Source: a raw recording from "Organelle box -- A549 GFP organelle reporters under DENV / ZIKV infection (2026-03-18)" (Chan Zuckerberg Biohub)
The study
Live A549 human lung adenocarcinoma cells, each well carrying one GFP-tagged organelle marker, were imaged in 3D every 6 h on a spinning-disk confocal, either uninfected (two replicate wells) or infected with Dengue or Zika virus.

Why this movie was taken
It is one of 18 uninfected control fields (wells A6 and B6) for the RAB11A marker; 9 Dengue and 9 Zika fields share its layout and fixed contrast. It was not chosen for what it shows. This field is in well A6, with no virus. Left: GFP-tagged RAB11A, a marker for recycling endosomes, as a maximum projection that may not span the whole cell depth, reduced in size and shown with gamma 0.7; the brightest parts can saturate. Right: label-free phase reconstructed from brightfield, one plane. Nucleus and membrane predictions are not shown. There are only 4 frames, at 0, 6, 12 and 18 h after the first; 0.353 µm per pixel. Cells can move, divide or detach unseen between frames. Bleaching, drift and focus are uncorrected, and fields of one well may overlap.

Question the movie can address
In uninfected cells, what do the RAB11A signal, cell shape and cell coverage look like at each time point, and do they change over 18 h?

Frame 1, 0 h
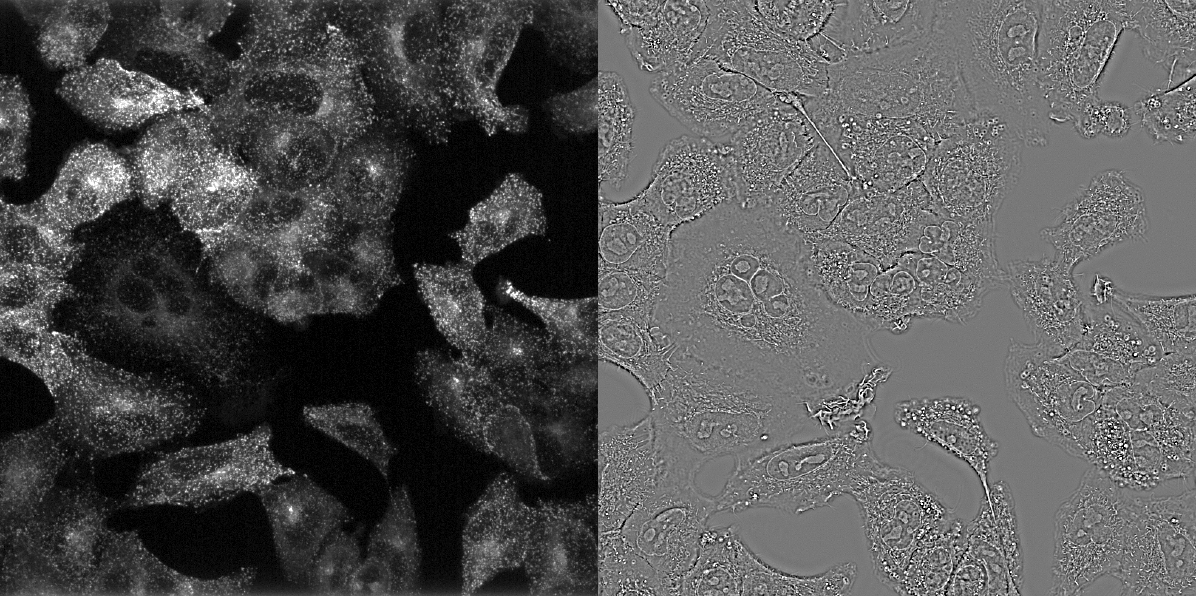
These uninfected A549 cells are a lung-derived epithelial line, filmed as a baseline for the Dengue and Zika wells. RAB11A is a small GTPase that, in its GTP-bound form, recruits effectors and motors to recycling endosomes. From other work, these carriers return internalised receptors, integrins and E-cadherin to the plasma membrane, often through a compartment near the centrosome. The experiment asks whether this distribution, cell shape and coverage hold steady over 18 h without virus.

At the start the cells form spread, adherent islands separated by bare substrate, so they still have room to migrate and grow. RAB11A marks many fine puncta throughout the cytoplasm and is largely excluded from nuclei. In some cells it also concentrates in a patch beside the nucleus, probably the pericentrosomal recycling compartment, and a few cells carry bright signal at a tapered end or edge, where membrane may be delivered. Brightness varies widely between neighbours, reflecting expression, cell thickness or both. One very large, flat cell holds several clustered nuclei in phase, suggesting failed cytokinesis or fusion; its RAB11A is dim and sparse, perhaps because it is thin or expresses little. A single time point cannot show vesicle movement or recycling rate.

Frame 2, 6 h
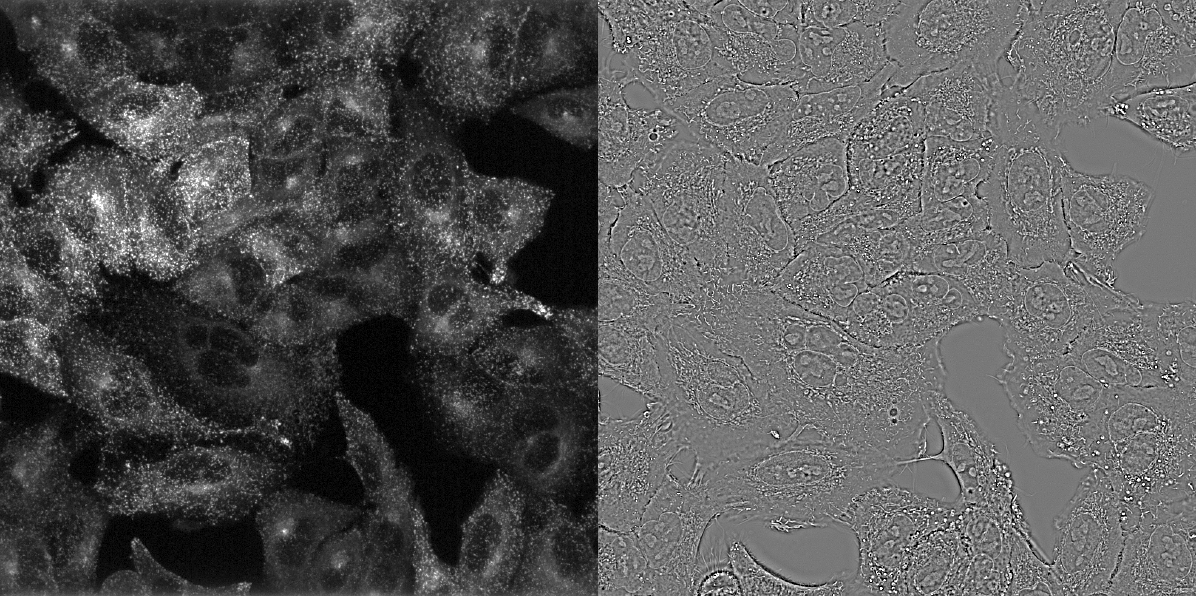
The separate islands are joining into a more continuous sheet as A549 cells spread and migrate into free substrate, so bare area falls from about a fifth of the field to under a tenth. Cells now bridge much of the channel between the central and right-hand groups, and several look flatter with broader contacts. Edge protrusion driven by actin and new adhesion probably does most of this.

Division probably contributes. A cell beside the lower bare patch, cut by the field edge, has rounded up and left retraction fibres on the substrate, most likely on entering mitosis, although interphase cells losing adhesion can look alike (PMC10165398). In the central island, two abutting cells with paired juxtanuclear RAB11A patches stand where one granular cell stood, perhaps its daughters.

The multinucleate cell has survived and moved: its nuclear cluster lies about 33 µm farther toward the open channel, while the cell just below it shifted only a few micrometres, so whole-field drift is unlikely. Neighbours occupy part of its former territory. Its RAB11A remains sparse, so the dimness is persistent.

Elsewhere RAB11A keeps its punctate pattern, nuclear exclusion and cell-to-cell variation. The recycling compartment keeps its overall organisation while cells rearrange; trafficking rates are not visible.

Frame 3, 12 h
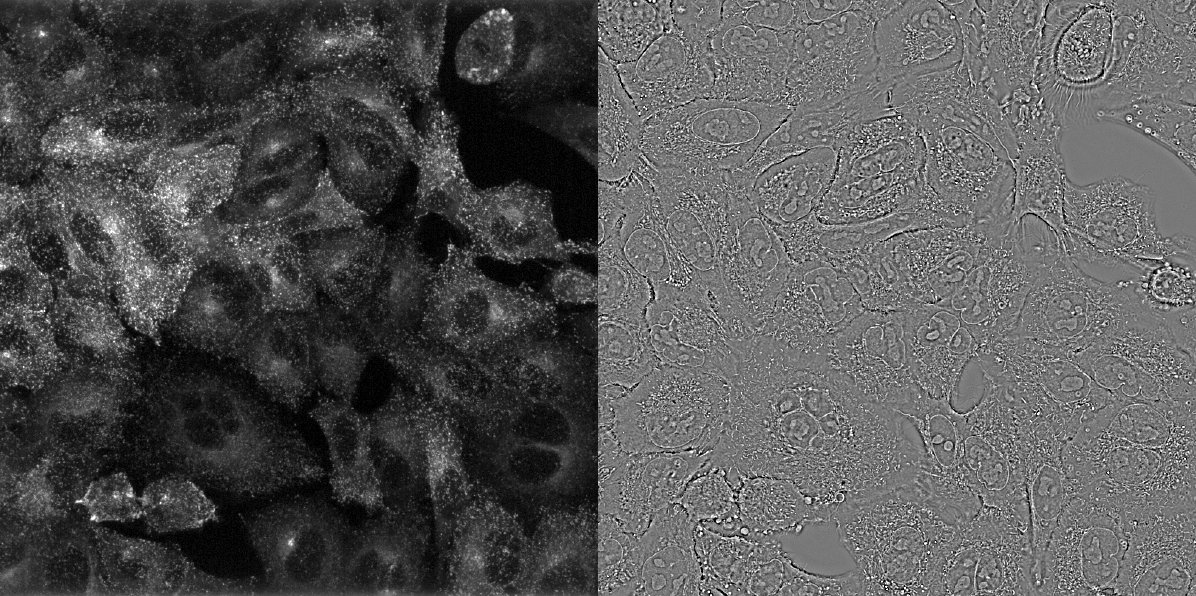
The A549 sheet is approaching confluence, with about 3-5% of the field still bare, and several cells look as if they are cycling. Cells have filled most of the channel, leaving a small gap, and the lower bare patch has shrunk; the largest open area is near the right-hand edge.

A cell beside that space has rounded up, with retraction fibres fanning onto the substrate in phase, as expected for mitotic entry (PMC9106588); no chromosome marker confirms it. A compact pair now lies where a single spread, bright cell lay at 6 h. The two touch at a narrow neck that carries some RAB11A, and each has a central patch, so they are probably its new daughters, the division itself unseen. From other work, Rab11 vesicles deliver membrane to the furrow and intercellular bridge (PMC13369889). The cell rounded at the lower edge at 6 h is gone, and adjacent flat nuclei lie close to its site. A round, rough-surfaced cell at the right edge could be dividing or dying. RAB11A looks bright in the rounded cell and the pair, probably because compact cells stack more vesicles in projection.

The multinucleate cell has moved a further 24 µm or so, and its RAB11A remains dim. The bright group's broad front has narrowed to a point. Puncta and juxtanuclear patches persist, so recycling endosomes keep their layout in spread cells.

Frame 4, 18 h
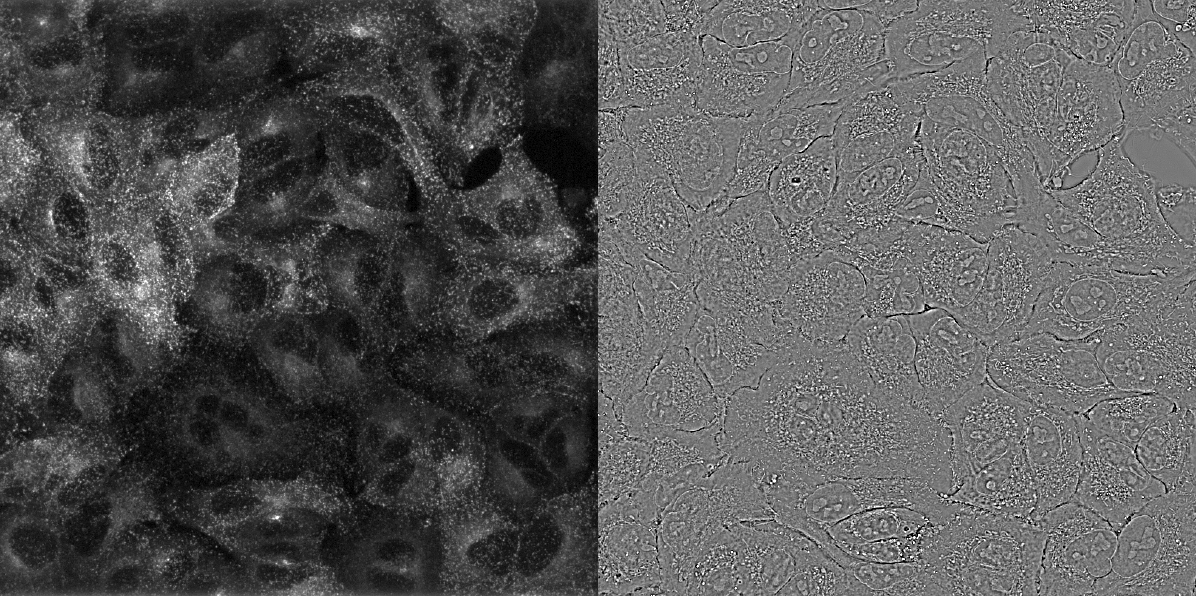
The A549 sheet is now almost confluent, with only about 1% of the field bare: cells have sealed the central gap and the lower bare patch, leaving a small oval opening and a larger patch near the right-hand edge. Spreading and migration probably did most of this, with division adding cells. Borders now meet neighbours on nearly every side.

The rounded cell and the compact pair seen at 12 h are gone, and flat cells with ordinary scattered RAB11A puncta occupy those sites. Completed mitosis followed by respreading fits, but these cells cannot be traced across six hours. A new compact couplet lies below the multinucleate cell, near where one cell with a single intense juxtanuclear patch stood at 12 h. Intense patches now flank the couplet on its outer sides, as two daughters with separate recycling compartments would show, so division probably continues in the crowded sheet. The round cell at the right edge is also gone, its fate unknown.

The multinucleate cell's nuclei have almost stopped moving, and it sits broad among its neighbours, still dim. The bright left-hand group stays about three times brighter than cells elsewhere, suggesting stable expression differences. Puncta and juxtanuclear patches persist, so recycling-endosome layout held over 18 h while coverage and shape changed. Infected wells therefore need time-matched comparison.

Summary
RAB11A helps return internalised receptors and adhesion proteins to the plasma membrane. Here it marks puncta throughout the cytoplasm and, in some cells, a patch beside the nucleus, probably the pericentrosomal recycling compartment. Signal is low over nuclei and varies among neighbours.

At 0 h, A549 cells form spread islands with about a fifth of the field bare. By 6 h they bridge much of the central channel. At 12 h the sheet is nearly continuous, and by 18 h only a small oval opening and a larger patch remain near the right-hand edge. Signs of division recur: a rounded cell with retraction fibres at 6 h, another plus a compact pair at 12 h, and a compact couplet with mirrored RAB11A patches at 18 h. Migration and spreading probably close most gaps, with division contributing; entry from outside the field is also possible.

A large multinucleate cell persists, its nuclear cluster moving about 33 µm by 6 h, a further 24 µm by 12 h, then little. RAB11A keeps its overall layout while the sheet reorganises.

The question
The movie answers this partly. All four frames show dispersed RAB11A puncta, low nuclear signal, occasional juxtanuclear patches and strong differences between cells, so I see no consistent redistribution over 18 h. Bare substrate falls from about 20% (0 h) to 8-9% (6 h), 3-5% (12 h) and 1% (18 h). Shapes change from many free-edged or tapered cells to mostly flat, mutually bordered cells, with rounding at 6 and 12 h. Mean RAB11A signal within cells falls by roughly 15% and puncta stand out slightly less. Three other uninfected fields, one from the same well and two from another, show the same directions to differing degrees, so this is probably part of the control baseline. Flattening, projection depth, focus or bleaching could each cause it. Six-hour gaps hide vesicle traffic and most cell identities.

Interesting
1. The multinucleate cell stays dim while it moves and changes shape. Low reporter expression, thinness or a real difference in recycling could explain this. I am fairly confident of its persistence but not of the cause. Full z-stacks, endogenous RAB11A staining and transferrin recycling would test it; a DNA marker with earlier filming could separate failed cytokinesis from fusion.

2. A bright group stays together at left, about three times brighter than cells elsewhere at 0 and 18 h, and its front narrows between 6 and 12 h. It could be a clone with high reporter expression moving collectively. Brightness persistence is fairly clear; common ancestry is a guess. Lineage tracking and a second constitutive reporter would test it.

3. At 0 h, a cell at right concentrates RAB11A in clusters at its tapered end, which looks crumpled in phase, and two tapered ends nearby are bright at 6 h. Recycling membrane may collect at a protruding or retracting edge, or membrane may simply fold there. Confidence is low. Imaging every few seconds with integrin and membrane markers could distinguish these.

